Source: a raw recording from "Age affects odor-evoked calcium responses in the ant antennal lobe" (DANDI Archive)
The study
The authors image odour responses in the antennal lobe of living clonal raider ants (Ooceraea biroi), and ask whether odour coding differs between young, nurse-like workers (about two weeks old) and older, forager-like workers (about two months old). Ants received one of five general odorants, one of two alarm pheromones, or paraffin oil solvent.

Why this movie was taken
It is one recording of many, from a 16-day-old worker given 48% propionic acid (general odorant), triggered from 2.4 to 7.4 s. GCaMP6s reports calcium in Orco-positive olfactory sensory axons in the glomeruli of the right antennal lobe (stated up lateral, right anterior; the picture may be rotated or mirrored). Two-photon, 40 volumes 1.21 s apart, 0 to 47.18 s; pixels 0.385 µm. Top row: mean of 4 planes 25-70 µm deep; bottom: 4 planes 85-130 µm deep; glomeruli elsewhere are missed. Left: fluorescence, with separate contrast for each row. Right: dF/F against the first 3 volumes (dark grey no change, brighter a rise, black a fall). Planes are aligned in x and y only; depth shifts can cause flicker or bright and dark mottling, and bleaching is uncorrected.

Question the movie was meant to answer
Does calcium in the glomeruli change around the odour, where, when and for how long, and can it be told apart from movement?

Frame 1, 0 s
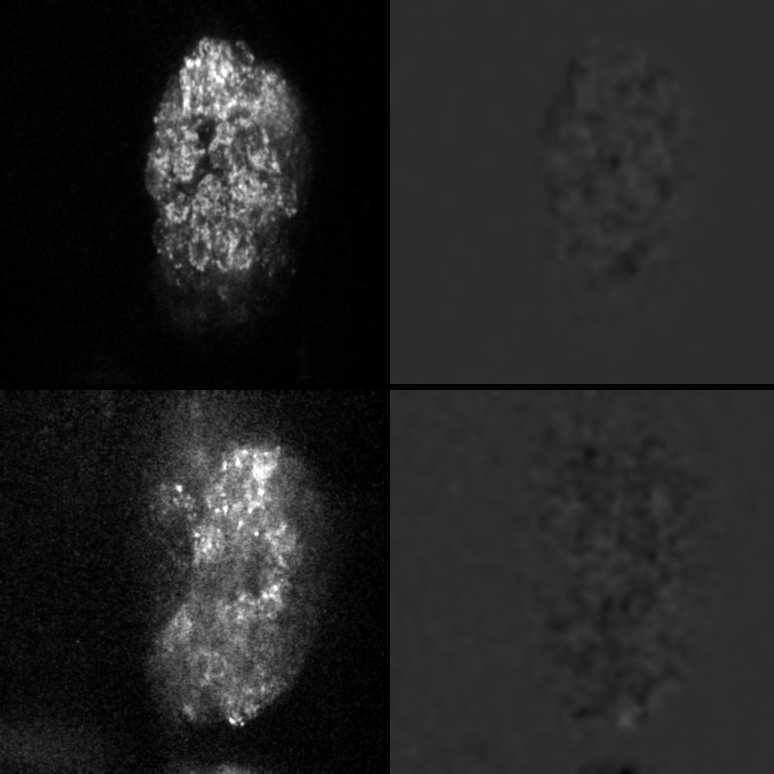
The antennal lobe is the ant's first olfactory relay. Sensory neurons in the antenna send their axons here, and in insects generally, axons carrying the same receptor converge on one glomerulus, where they contact projection neurons and local interneurons. Clonal raider ants have roughly 500 glomeruli, reflecting their large odorant receptor family. Orco is the co-receptor these receptors need to form odour-gated channels. When an odorant opens them, spikes reach the axon terminals and calcium enters, so GCaMP6s reports the input to the lobe rather than its output. Propionic acid tests which glomeruli a general odorant recruits in this young worker. Acids can also act through ionotropic receptors, whose Orco-negative neurons would go unseen here.

The lobe is now at rest, more than two seconds before the trigger. Resting GCaMP6s outlines crowded glomeruli in the shallow planes, many with brighter rims where labelled axons probably concentrate. The dark clefts between them lack labelled axons and may hold tracheae or other neurites. Deeper glomeruli are less distinct, partly through light scatter. No glomerulus stands out in dF/F, but this volume helps define the baseline, so near-zero values are expected; its faint mottling sets the noise against which a response must be judged.

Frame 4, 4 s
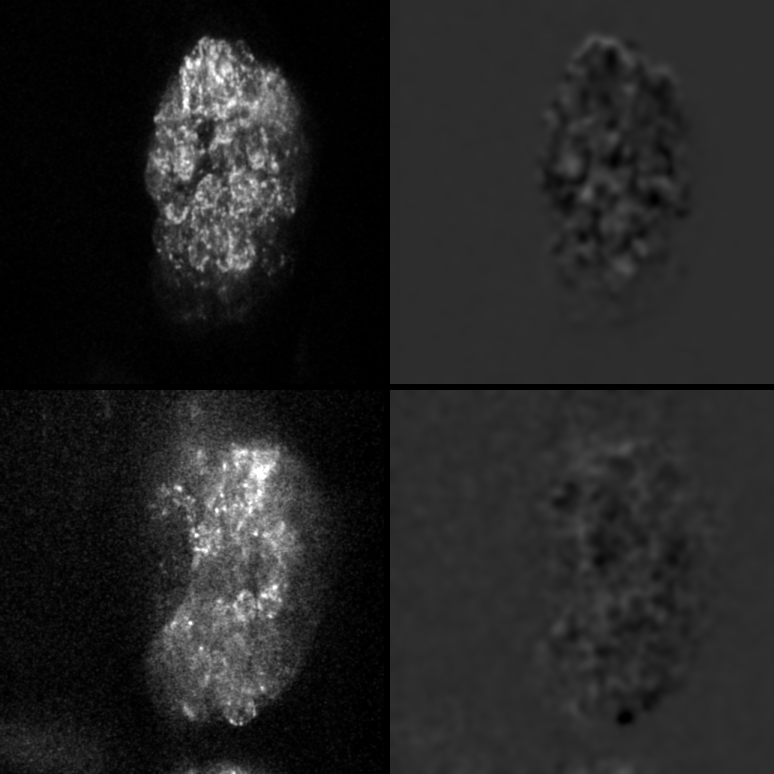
The lobe shows no clear odour response yet, about 1.2 s after the trigger. This may simply be too early: in an alarm-pheromone recording from this ant, the first glomerulus begins to brighten about 3.6 s after the trigger. What shows instead is the after-effect of a depth shift. At 1 s another level of the shallow lobe was in section, with paired rings beside the central cleft; by 2.4 s they were gone, and the section has since held nearly still. The baseline averages both levels, so small rises now lie beside falls across the shallow lobe and along its anterior or lateral rim, whereas calcium entry should brighten selected glomeruli as units. A deep glomerulus at the lobe's edge has also turned from a bright spot into a ring with a dark centre, as if cut at another level.

The shift came too early for much delivered odour to have acted, and a jump occurs at the same volume in two other recordings from this ant. The start of recording is therefore a likelier cause than odour or a chance muscle contraction. Weak responses could be hidden; a sustained rise confined to whole glomeruli would be more convincing.

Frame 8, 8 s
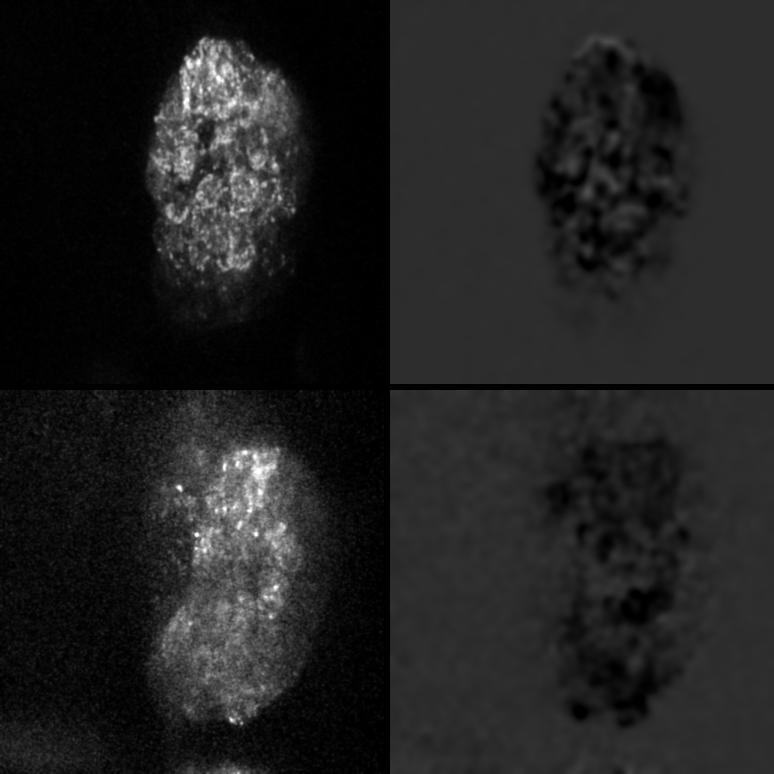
The sensory axons still show no clear calcium rise through the rest of the odour trigger, although in this ant's alarm-pheromone recording a glomerulus was already rising strongly by 7 s. The shallow outlines stay almost fixed from 2.4 to 8 s, so their gradual dimming, to about 11% below baseline, is not mainly a change of section. Bleaching probably contributes, since a smaller decline occurs with the alarm odour. About 1 s after the trigger ends the deep lobe changes abruptly: it dims by a further 8% or so within one volume, and its ring-shaped glomeruli, both the cluster midway along it and the one at its edge, largely disappear from the section.

Lower calcium or inhibition of axon terminals could dim glomeruli, but would not by itself replace their outlines so abruptly, so the deep tissue has probably moved in depth. The ant may have moved, or haemolymph pressure changed. A similar drop recurs at this time in a second propionic acid recording from this ant but not in its alarm recording, so a link with the odour is plausible, though not proven. Propionic acid may recruit few Orco axons here, but movement could mask a weak response.

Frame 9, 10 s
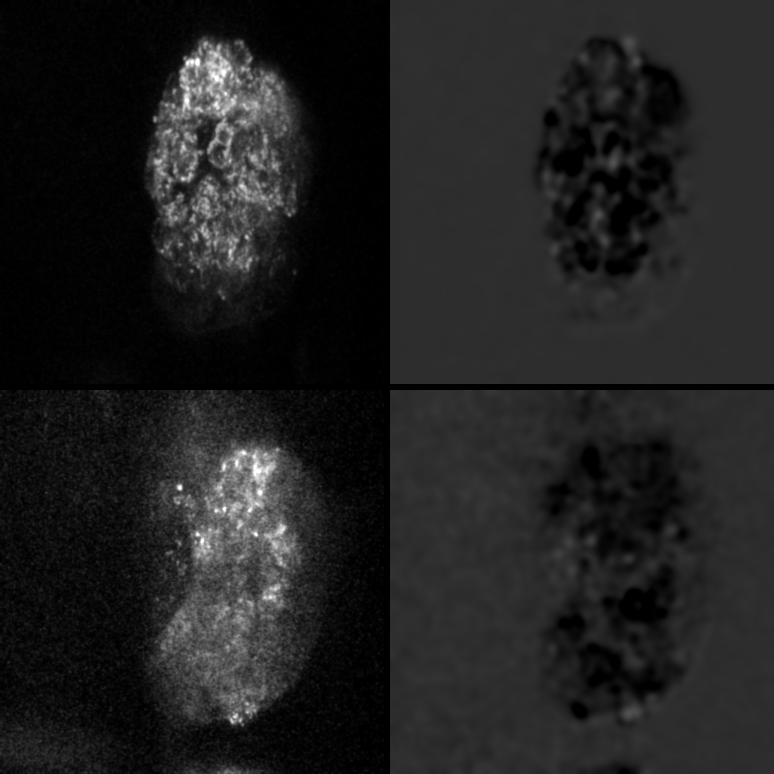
The shallow lobe now jumps in depth too, about 2 s after the odour trigger ends, and its sensory axons still show no convincing calcium response. Two stacked, ring-shaped glomeruli stand beside the central cleft, as they did at 1 s before any odour, so much of the tissue has swung back toward a level it occupied earlier. The paired rings farther along the lobe lose their outlines, so the shift is uneven. Large, sharp-edged falls in dF/F fill much of this region, with thin pale rises between them. Such exchange of outlines shows different levels of glomeruli entering the imaged planes better than it shows terminals losing calcium, although odour-evoked presynaptic inhibition could still contribute.

The deep lobe changes less, and the ring-shaped glomeruli lost by 8 s have not yet returned, so its displacement outlasts a single volume. The tissue may be tilting or deforming unevenly. A cluster of puncta brightens at the deep lobe's far tip, but its small rise lies next to a strong fall and the ring outline there is missing, so it is only a weak candidate for a delayed response.

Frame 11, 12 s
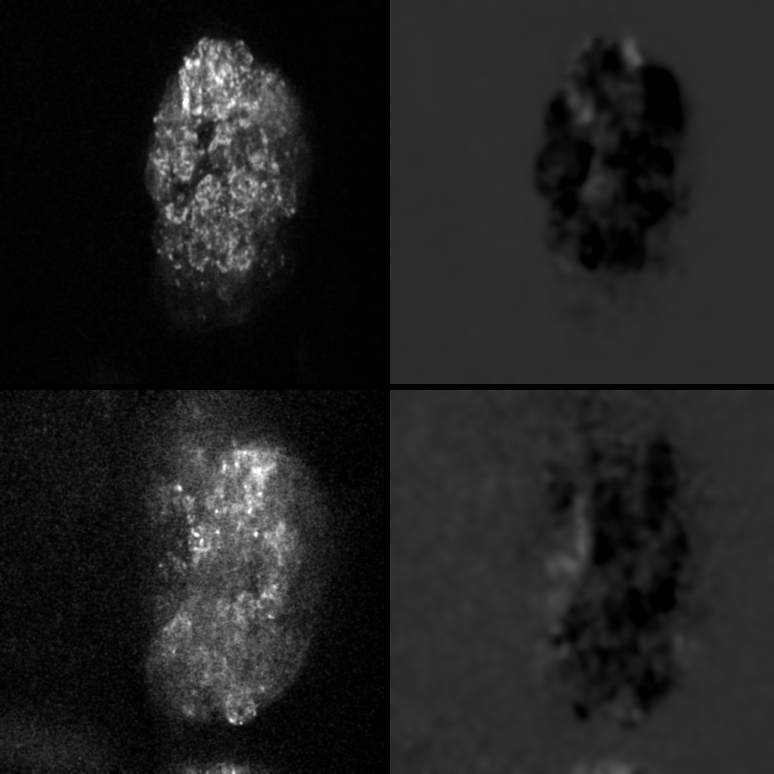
The antennal lobe settles after its jump, about 4 to 5 s after the trigger ended, but its sensory axons stay dimmer than before. The rings beside the shallow cleft fade at 11 s and are lost by 12 s, while parts of the deep mid-lobe rings and the ring at the deep far tip return without a clear calcium rise. At 11 s the shallow outlines again resemble those of the first second, yet that lobe remains about 16% dimmer, and whole patches fall smoothly. A changed section explains sharp mottling better than this broad loss. Bleaching is probably part of it, but the alarm recording from this ant is only about 7% down at the same time, so presynaptic inhibition or lower resting calcium is also possible.

The clearest rise, about 20%, lies at the stated lateral end of the shallow lobe, opposite its tip, where a small ring-shaped glomerulus enters the section; a weaker one begins just lateral to the cleft. A pale strip along the deep lobe's concave edge follows a tissue boundary and a row of puncta, so movement is likelier than calcium entry. A faint, glomerulus-sized rise below the shallow cleft remains ambiguous.

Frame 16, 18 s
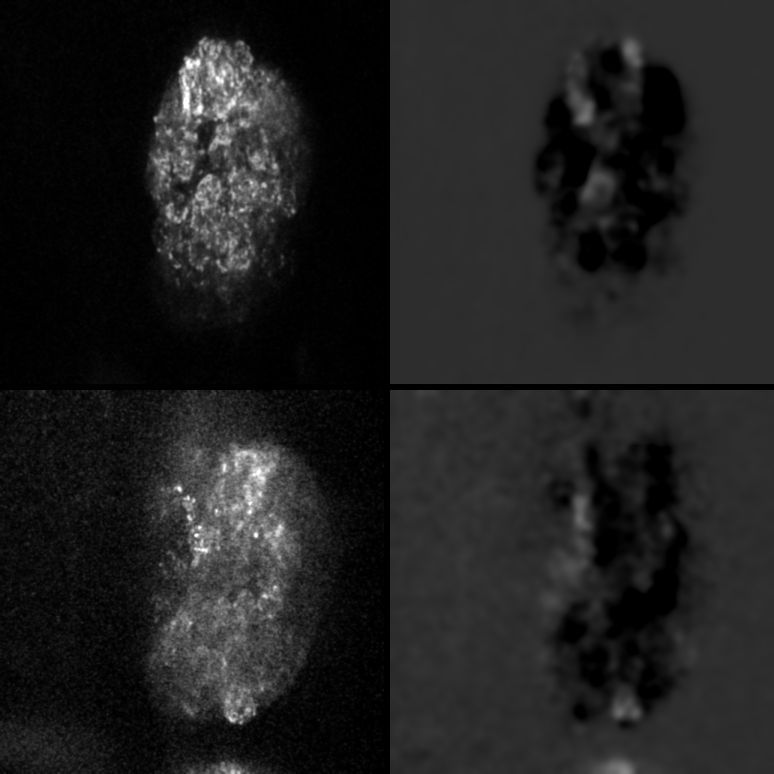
The lobe has settled into a slow drift, and the sensory axons still show no response that can be separated from it. The abrupt jumps have stopped, but rises and falls strengthen together, including a dark band along the deep lobe's convex edge. Slow relaxation of the tissue after the earlier displacement is a probable cause.

The two strongest shallow rises, each about 25% or more, are the small glomerulus at the lateral end and a patch just lateral to the central cleft, where a bright labelled wall lengthens. A weaker patch below the cleft has become rounded, and the ring-shaped glomerulus at the deep far tip brightens across much of its area. All are compact enough to be calcium signals. Their lateness does not exclude that: in this ant's alarm recording, rises peak about 6 s after the trigger ends and outlast it by tens of seconds. However, those begin during the odour, whereas these begin some 3 to 5 s after it. Changing outlines, and parallel brightening of labelled material beyond the deep far tip, outside the lobe, favour a shared shift in section. Lingering odour or delayed activity remains possible; bleaching may deepen the falls.

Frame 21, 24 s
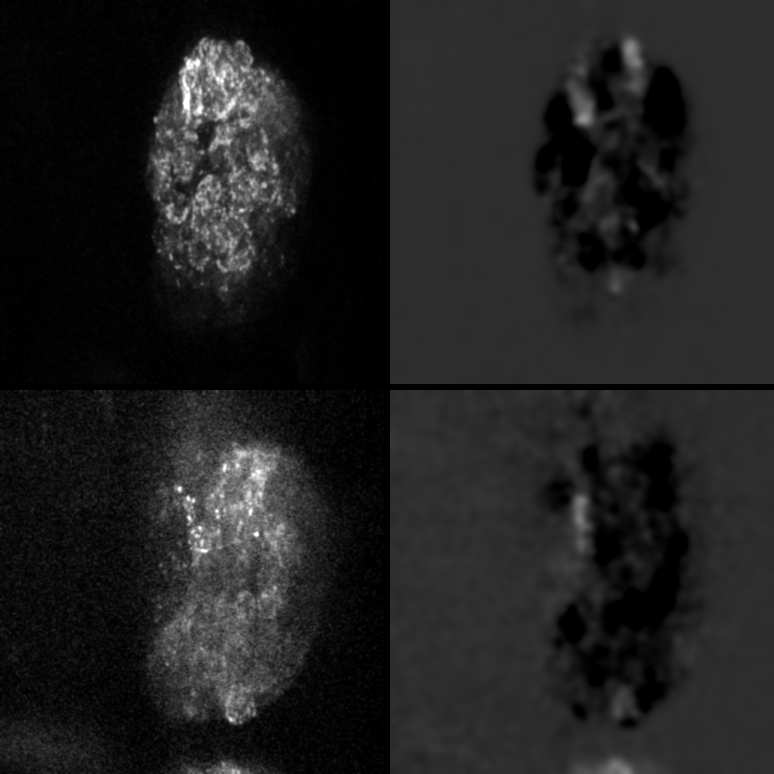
The lobe keeps deforming slowly and unevenly, and its compact rises now part ways. From 18 to 24 s the two strongest, at the shallow lateral end and just lateral to the cleft, keep growing from about 25% to nearly 40%. Over the same interval the rounded rise below the cleft sinks to baseline, and the far-tip deep glomerulus loses most of its dF/F gain while its ring remains visible. Calcium clearance from axon terminals could produce that decline, so a late, weak transient cannot be excluded there. The labelled material beyond the far tip stays bright, so its parallel with that glomerulus is incomplete and is weaker evidence for a shared shift.

Movement still explains more of the pattern. Just lateral to the cleft, the bright labelled walls of neighbouring glomeruli lengthen and sharpen as the rise grows, rather than one fixed glomerulus filling. The paired falls low in the shallow lobe shrink as a small rise emerges at its tip, while falls along the posterior flank grow. Along the deep concave edge, the diffuse rise fades but the narrow strip beside the puncta persists, as expected for a displaced boundary; bleaching may contribute to the fading.

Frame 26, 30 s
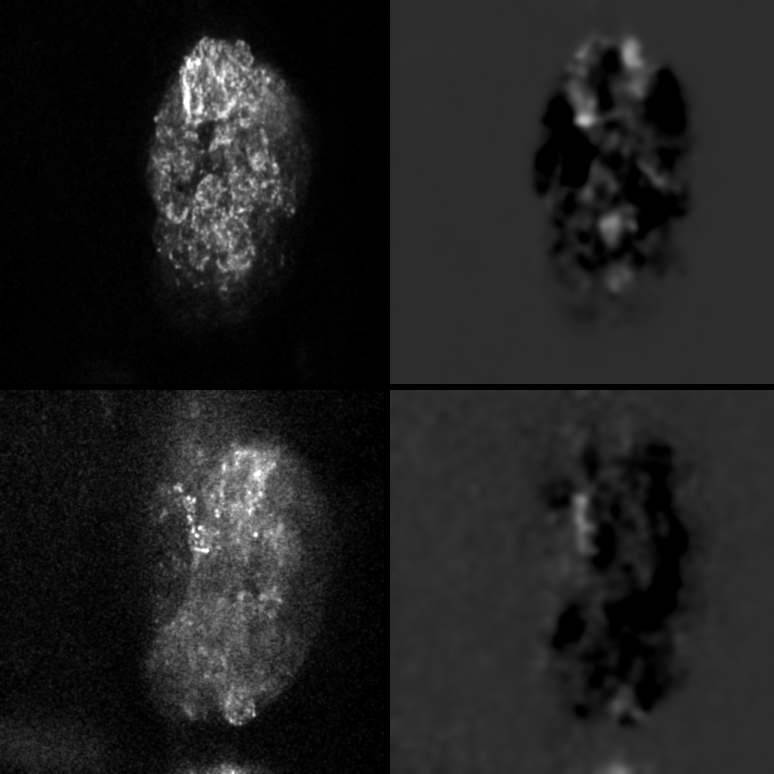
The shallow antennal lobe keeps creeping smoothly through the imaged planes, some 17 to 23 s after the trigger ended. The rises at its lateral end and just lateral to the cleft grow on, past 50%, still alongside lengthening labelled walls. A new compact rise also grows volume by volume partway between the cleft and the shallow tip. It is about the size of a glomerulus, but it appears as the paired falls beside it shrink and break up. The ring-shaped outlines nearby blur while labelled material fills in between them, so a different level of glomeruli entering the section is likelier than calcium entering terminals this late. Spontaneous or delayed activity cannot be excluded.

The deep lobe changes less: the strip beside the puncta and the dark convex band both persist. The far-tip glomerulus keeps its ring as its average signal falls to or below baseline, leaving only a small central rise. The labelled material beyond it flickers without steadily dimming, so the two do not clearly change together. No odour-locked response emerges.

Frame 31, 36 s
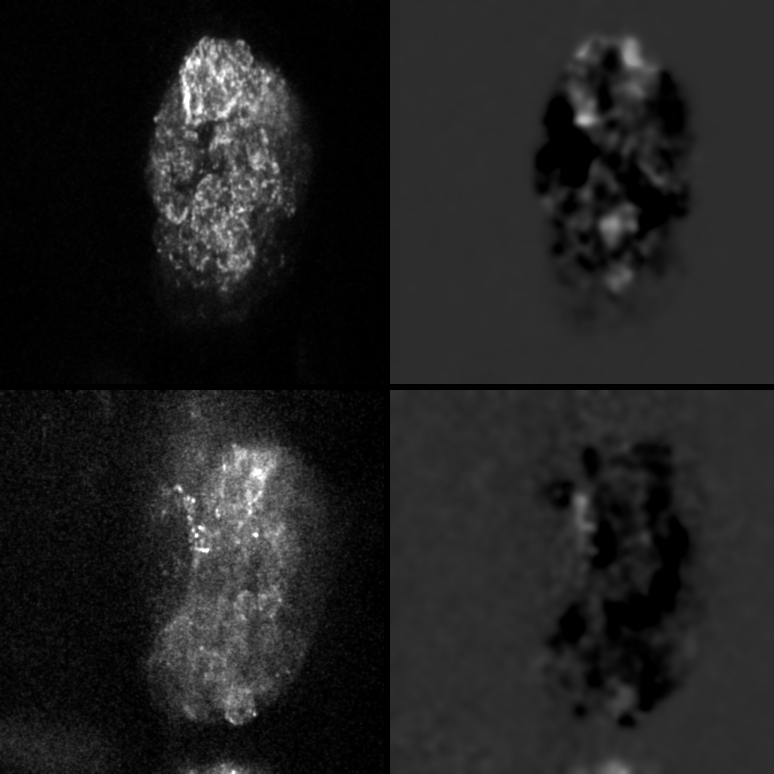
The deep antennal lobe keeps deforming slowly, nearly half a minute after the trigger ended, and parts of it look more like the earlier section. Small ring-like outlines become clearer in the mid-lobe cluster that was lost by 8 s, while the dark convex band narrows and lightens, most clearly in its upper part. The deep lobe as a whole, however, has not come closer to its position during the odour, so this is a local change rather than a return. Bleaching alone would not restore signal or outlines. Recovery from presynaptic inhibition could lift the falls, but sharpening anatomy favours movement.

The shallow lobe changes in the same gradual way: the large fall on its convex flank shrinks, whereas the opposite flank stays dark, so the tissue is not moving as one rigid block. All three strong shallow rises, at the lateral end, just lateral to the cleft and between cleft and tip, now level off without decaying, as expected for glomeruli that have settled in the section, although sustained calcium cannot be excluded. The far-tip deep glomerulus loses more of its remaining gain, and no new odour-locked activity appears.

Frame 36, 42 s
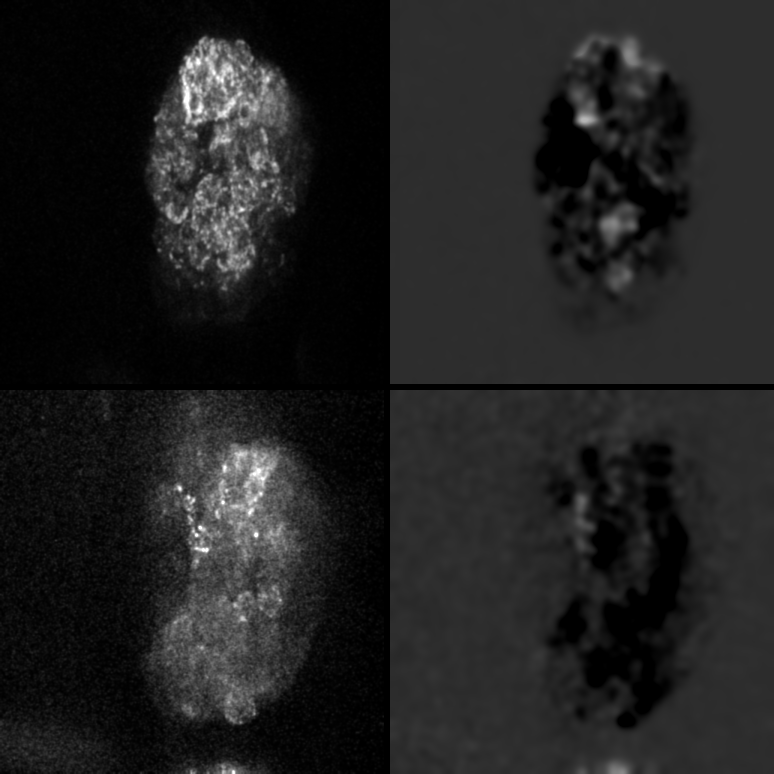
The deep lobe keeps changing section slowly, and its sensory axons show no new activity some 29 to 35 s after the trigger ended. Two small ring-shaped glomeruli become distinct in the mid-lobe cluster, yet falls spread and merge across the lower lobe and the dark convex band stops receding. The clearer rings may therefore be a different level of the same cluster rather than a return to the earlier position. Bleaching could add to the spreading falls, but would not sharpen outlines. The far-tip glomerulus keeps its ring while its remaining dF/F gain all but disappears, leaving no sustained response there.

The shallow lobe also keeps changing gradually. Falls along its upper convex flank lighten further, whereas the opposite flank stays dark. The rise at the lateral end shrinks from about 53% to 40%, while those just lateral to the cleft and between cleft and tip barely change. A single odour transient would not readily account for such separate courses, and the steady rises suit glomeruli held in section better than decaying calcium, although tonic calcium remains possible.

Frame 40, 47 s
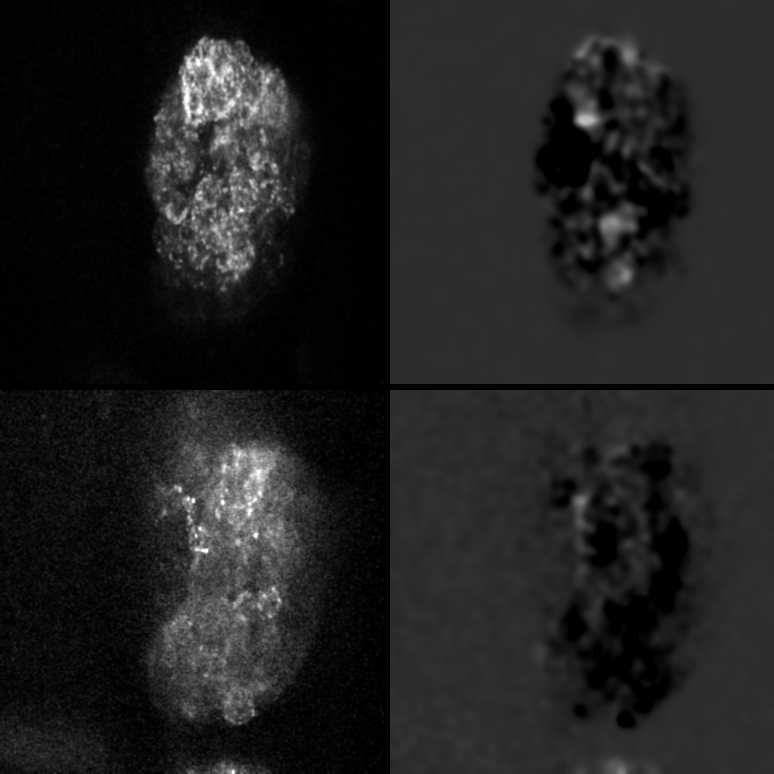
The antennal lobe is still deforming slowly when the recording ends, about 40 s after the trigger ended, and its sensory axons show no new activity. In the deep lobe, the dark convex band narrows and starts to break up, falls in the lower lobe remain widespread, and one of the two mid-lobe rings loses its outline while its neighbour persists, again suggesting uneven movement through depth. The strip beside the puncta partly persists. Its duration alone does not rule out calcium, since the alarm response in this ant is still visible at this time, but that response is steadily decaying.

In the shallow lobe the posterior flank stays dark, the convex flank is nearly back to baseline in places, and the rises just lateral to the cleft and between cleft and tip hold while the lateral-end rise shrinks further.

Overall, no glomerulus shows a rise that begins with the odour. A similar late pattern appears in this ant's second propionic acid recording and much less in its alarm recording, so it may be linked to the odour, either as delayed or inhibitory signals or as a repeatable movement. This trial cannot separate these, nor establish that the lobe failed to respond.

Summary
Antennal sensory neurons carry odour information into the antennal lobe. In insects generally, axons sharing a receptor converge on one glomerulus. Odour-gated Orco channels drive spiking, and calcium enters the terminals, so GCaMP6s reports input to the lobe. At rest the lobe shows crowded, often rim-bright shallow glomeruli and less distinct deep ones; a depth jump at 1 s, before the odour, contaminates the baseline. During the trigger (2.4-7.4 s) the section is nearly still, the lobe dims slowly, and no whole glomerulus brightens. At 8-10 s deep rings disappear, and the shallow lobe jumps back toward the level seen at 1 s. At 11 s the shallow outlines are largely restored, but the lobe stays about 16% dimmer. Compact rises then build up. Those below the shallow cleft and at the deep far tip peak near 15-18 s and fade; stronger ones at the shallow lateral end and just lateral to the cleft pass 50% by 30 s, and another grows between cleft and tip. The lateral-end rise then shrinks while the others hold to 47 s. Outlines change alongside, consistent with slow, uneven deformation. Bleaching or presynaptic inhibition may contribute to the falls.

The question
This movie answers the question only partly. Fluorescence changes after the odour, but I cannot identify a glomerular calcium response separable from movement. The same ant does respond detectably: with the alarm pheromone, a few compact glomeruli brighten from about 3.6 s after the trigger, before it ends, approach or exceed 80%, peak near 13 s and decay over tens of seconds. No such rise occurs here. The later rises start some 3 s or more after the trigger ended and grow as outlines change. Yet their pattern, and the dimming at 8-10 s, recur in a second propionic acid recording from this ant and much less in its alarm recording. They may thus be odour-linked, whether as movement, inhibition or delayed excitation. Weak responses could remain hidden, so this trial does not show that Orco axons failed to respond.

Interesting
1. The late rises repeat in the same places when this ant smells propionic acid again, including the shallow lateral end, the patch lateral to the cleft and the deep far tip. This could be delayed activity or a repeatable deformation of the brain; changing outlines favour the latter. Confidence is low. Solvent trials in the same ant, with a calcium-insensitive reference fluorophore and depth registration, would test it.

2. The dimming and displacement fall within about 2 s of odour offset. The ant may move, or haemolymph pressure may change, in response to the acid; lowered calcium in the axons may add to the dimming that outlasts the shallow jump. Movement is likely; the link to odour is moderately supported by the repeat recording and the alarm comparison. Filming the antennae, mouthparts and body during odour, solvent and no-stimulus trials would test it.

3. Many glomeruli have bright rims and darker centres. Orco axons may concentrate in an outer shell, leaving the core to other neurites; in hornets, sensory axons enter through an outer rim with claw-like endings (PMC5469875). Confidence is moderate, since the rims recur but planes are averaged. High-resolution immunostaining of GCaMP with synaptic and projection-neuron labels would test this.

